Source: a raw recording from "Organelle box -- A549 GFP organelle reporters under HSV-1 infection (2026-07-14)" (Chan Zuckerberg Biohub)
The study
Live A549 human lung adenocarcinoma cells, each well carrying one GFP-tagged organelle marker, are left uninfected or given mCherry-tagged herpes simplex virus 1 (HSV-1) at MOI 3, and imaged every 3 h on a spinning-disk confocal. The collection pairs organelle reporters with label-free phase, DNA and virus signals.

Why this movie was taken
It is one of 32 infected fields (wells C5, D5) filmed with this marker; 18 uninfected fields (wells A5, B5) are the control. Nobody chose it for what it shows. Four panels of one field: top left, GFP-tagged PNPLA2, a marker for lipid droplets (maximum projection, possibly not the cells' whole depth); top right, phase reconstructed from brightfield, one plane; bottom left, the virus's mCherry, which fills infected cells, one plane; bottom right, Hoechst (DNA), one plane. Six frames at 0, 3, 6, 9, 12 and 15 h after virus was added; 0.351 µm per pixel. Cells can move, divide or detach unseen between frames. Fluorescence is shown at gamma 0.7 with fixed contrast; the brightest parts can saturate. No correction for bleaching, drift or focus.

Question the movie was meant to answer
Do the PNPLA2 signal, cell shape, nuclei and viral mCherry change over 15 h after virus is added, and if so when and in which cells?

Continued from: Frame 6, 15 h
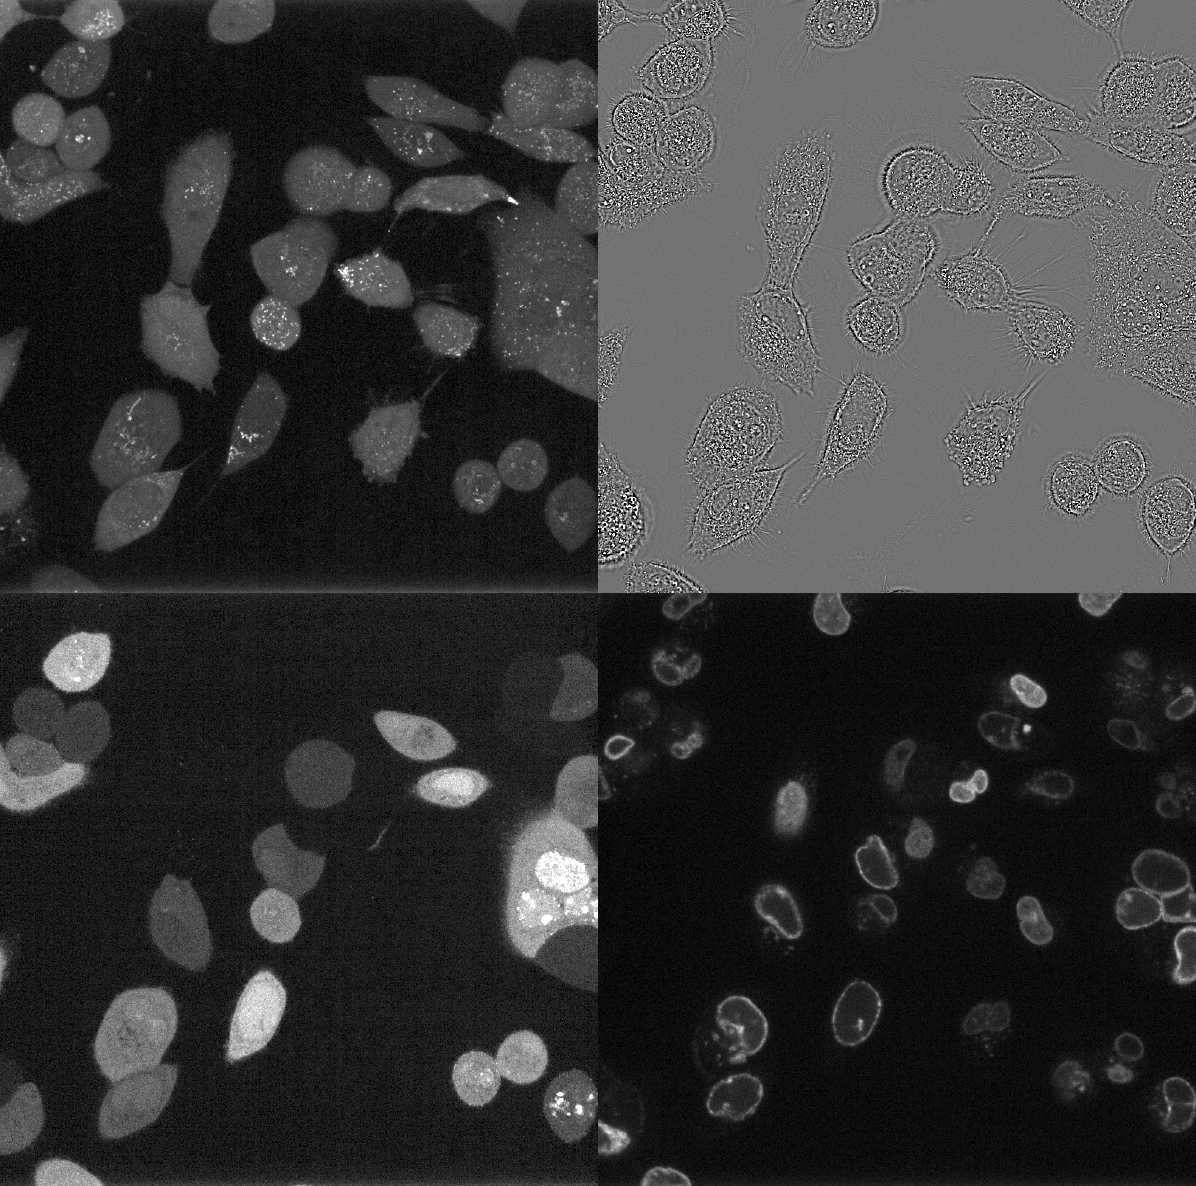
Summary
HSV-1 takes over the nucleus, and these A549 cells show the takeover spreading unevenly. At 0 h, flat cells carry PNPLA2 on puncta, probably lipid droplets, and in a diffuse pool. By 3 h, some cells retract and bleb before any makes detectable mCherry; retraction spreads through the patch by 6 h and continues, so cell cover falls from about 65% to 39% of the field by 15 h without a fall in the number of nuclei. mCherry first becomes detectable at 6 h in a few cells, including the spindle cell, spreads more widely at 9 h and reaches most of the patch by 12–15 h, as expected if cells differ in viral dose or permissiveness. Chromatin moves to a Hoechst rim around dark interiors, in some cells before clear reporter, most likely as replication compartments expand; in other cells, compartment growth and chromatin marginalization occur together (PMC6832731). At the right, separate neighbours probably fuse between 6 and 9 h into a large mCherry-filled cell with several rimmed nuclei, in which mCherry-rich domains have grown by 15 h. PNPLA2 responds cell by cell: puncta decline in some cells, persist or clump in others, and threads appear in a few from 9 h. Most infected cells remain attached at 15 h, so the movie ends before any general lysis.

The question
The movie, read beside controls, answers much of this. Viral mCherry clearly changes: absent at 0 and 3 h, present in a minority at 6 h, widespread by 9–12 h and brighter at 15 h. Nuclei change clearly in many mCherry-positive cells, with Hoechst rims from 6 h and most plainly at 9–15 h; two other infected fields share emptied, rimmed nuclei, which two uninfected fields lack. Shape changes from 3 h, also in cells that stay negative, such as the broad cell beside the teardrop. Three uninfected fields spread to about 78–85% cover by 15 h, whereas two other infected fields shrank to 38–40%. Progressive contraction therefore goes with virus exposure, but the small change at 3 h does not separate from controls, and an effect of the inoculum is not excluded. PNPLA2 changes form without one shared direction. Its puncta also fade in uninfected cells, so their fading cannot be read as virus-driven droplet loss.

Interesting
PNPLA2 threads appear in the large round cell (9 h), the left-edge cell (9 h), the fibre-fringed cell (12 h) and the spindle cell (15 h), and persist in the lower-left cell. Similar tangles occur in two other infected fields; none as prominent was seen in three uninfected fields, although a few dim cells there show a fine mesh. The association with infection is suggestive, the identity uncertain. PNPLA2 accumulates on ER when its delivery to droplets is blocked (PMC3138737), and mitochondria elongate and branch in HSV-1 infection (PMC9262197), so either membrane, or lined-up droplets, is possible. A neutral-lipid dye with ER, mitochondrial and microtubule markers would test this.

Cells contract before detectable mCherry, and some never show it. Early viral proteins, neighbour signals or the inoculum could act. I am confident of the order and of the contrast with uninfected fields, not of the mechanism. Mock inoculum, UV-inactivated virus and an immediate-early reporter would separate these.

The right-hand cell concentrates mCherry inside its nuclei, as does the bright-tipped cell at 15 h, although in most cells the reporter is diffuse. Fusion is probable, because neighbours with different PNPLA2 levels became one even cytoplasm; but multinucleated cells also occur uninfected, and which viral product carries mCherry is not stated, so large replication compartments are only moderately likely. Staining ICP8 and membranes, with faster imaging and z-stacks, would test this.

